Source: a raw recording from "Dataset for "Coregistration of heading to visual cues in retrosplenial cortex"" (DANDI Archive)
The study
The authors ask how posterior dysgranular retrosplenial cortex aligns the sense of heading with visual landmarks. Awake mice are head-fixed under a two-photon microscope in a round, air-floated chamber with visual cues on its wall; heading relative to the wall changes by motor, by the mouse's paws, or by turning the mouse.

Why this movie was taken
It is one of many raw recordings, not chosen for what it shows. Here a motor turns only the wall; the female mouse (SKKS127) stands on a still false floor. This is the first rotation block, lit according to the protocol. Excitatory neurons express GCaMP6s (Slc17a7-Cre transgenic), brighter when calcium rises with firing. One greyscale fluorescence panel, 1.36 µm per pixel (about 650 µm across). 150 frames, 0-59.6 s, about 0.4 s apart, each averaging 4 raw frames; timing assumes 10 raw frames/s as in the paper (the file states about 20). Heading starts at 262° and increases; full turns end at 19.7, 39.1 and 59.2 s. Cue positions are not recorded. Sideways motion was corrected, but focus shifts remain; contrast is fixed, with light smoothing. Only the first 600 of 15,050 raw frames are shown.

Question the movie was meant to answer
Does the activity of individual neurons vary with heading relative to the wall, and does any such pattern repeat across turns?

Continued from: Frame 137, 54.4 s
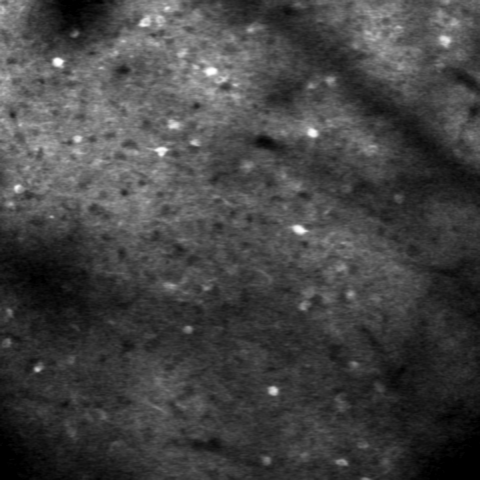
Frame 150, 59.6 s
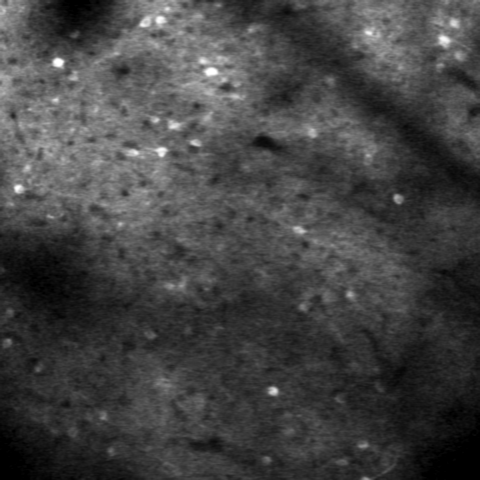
The population's shared rise near 180-225° returns only weakly on turn three, and excitatory activity then shifts to a distinct set of neurons as the wall turns about 85°, to roughly 265°, slowing as the third turn ends at 59.2 s. Around 56.4-56.8 s, near 225-233°, a dense-region soma lights up beside the neuron with short processes, and a few sparse-region cells brighten, most of them briefly. Recruitment is milder than on earlier turns, so any visual bias in this range is weak and arousal or movement may set its strength.

As that passes, the bright central soma fades by 58.0 s. Meanwhile a neuron below the large vessel shadow climbs steadily from 55.2 s, and cells across that shadow rise between 56.8 and 58.0 s. One of these is active near 230-240° on all three turns, but it also brightens at several other angles, so this is not a clear heading response.

At 59.6 s several dense-region somata brighten with the neuropil, possibly a small new bout. Over three turns, activity changes at every angle, yet the same angle does not bring the same population pattern back.

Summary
Posterior dysgranular retrosplenial cortex combines visual and heading signals, and GCaMP6s reports its excitatory neurons' spiking as calcium that rises within a few hundred milliseconds and clears over seconds. Only the wall turned, so the vestibular organs should have reported no matching rotation. Activity appeared in two forms.

Neuropil and many somata rose together in shared bouts every few seconds: most strongly at 2.0 and 4.0, 15.6, 30.8 and 35.6-37.2 s, and more mildly at 7.6, 12.8, 19.6, 21.6, 25.2, 29.2, 44.4, 46.0, 48.8 and 56.4 s. These bouts did not keep to wall angle; the neuropil's time course was, if anything, slightly opposite between turns. Bursts began near 180° on two turns but only weakly on the third, and mild rises near 70-80° came on all three, after the wall had slowed and sped up again. Fine detail tended to soften as bouts began, so arousal or paw movement, with the brain shifting in depth, is a likely driver. In running mice such shifts reach several micrometres (PMC7318612).

Between bouts, small sets of neurons took over from one another, some rising while others fell. This suggests cell-specific input, possibly partly visual. The population was notably quiet around 38-44 s. Focus changes explain some of these exchanges.

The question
Individual neurons' activity varies as the wall turns, but a pattern that repeats across turns is not shown. Over 366 somata, responses on different turns resembled each other no more than expected by chance. Strong tuning in about a fifth of cells would have been detected, but a small minority could be missed; in freely moving mice 12% of retrosplenial cells met a head-direction criterion (PMC10932540). The best candidates held for two turns. The soma above a small dark profile near the centre and one in the lower dense region are bright at 10.0 and 29.2 s (71° and 70°), yet dim at 48.4 s (67°). That central soma and a second one fade from about 105° on turns one and two. Several apparent repeats were different cells at matched angles. Three turns, shared bouts, slow calcium decay and focus shifts prevent a claim of tuning; traces from the many turns of the full recording are needed.

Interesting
1. The shared bouts weaken with repetition: mean neuropil signal falls about 14% from turn one to turn three, while the lulls between bouts stay nearly as bright, which makes simple bleaching unlikely. The network may be adapting to the stimulus, or the mouse may be settling after motion onset. Confidence is low to moderate. Pupil, paw and running records, with stationary-wall and reversed-rotation blocks, would separate these.

2. The set of visible neurons changes over the minute, then partly reverses. Many somata bright on turn one are gone by 24 s; about a quarter of them reappear at 36.8-38.0 s, just as somata bright since turn two dim, and then vanish again. The similarly sharp burst at 30.8 s brings almost none back. A slow drift in imaging depth that briefly reversed during movement explains this best (moderate confidence), although slow changes in excitability could add to it. Volumetric imaging with a calcium-insensitive red label would test it.

3. A long process is partly visible at 0.0 s without its aligned soma, then bright with it at 10.0 s, and stays faint when that soma is bright at 15.6-16.8 s. If they belong to one neuron, its dendrite may carry calcium independently of somatic spiking. Confidence is low, since focus could do this. Sparse labelling with fast multiplane imaging would trace the connection.

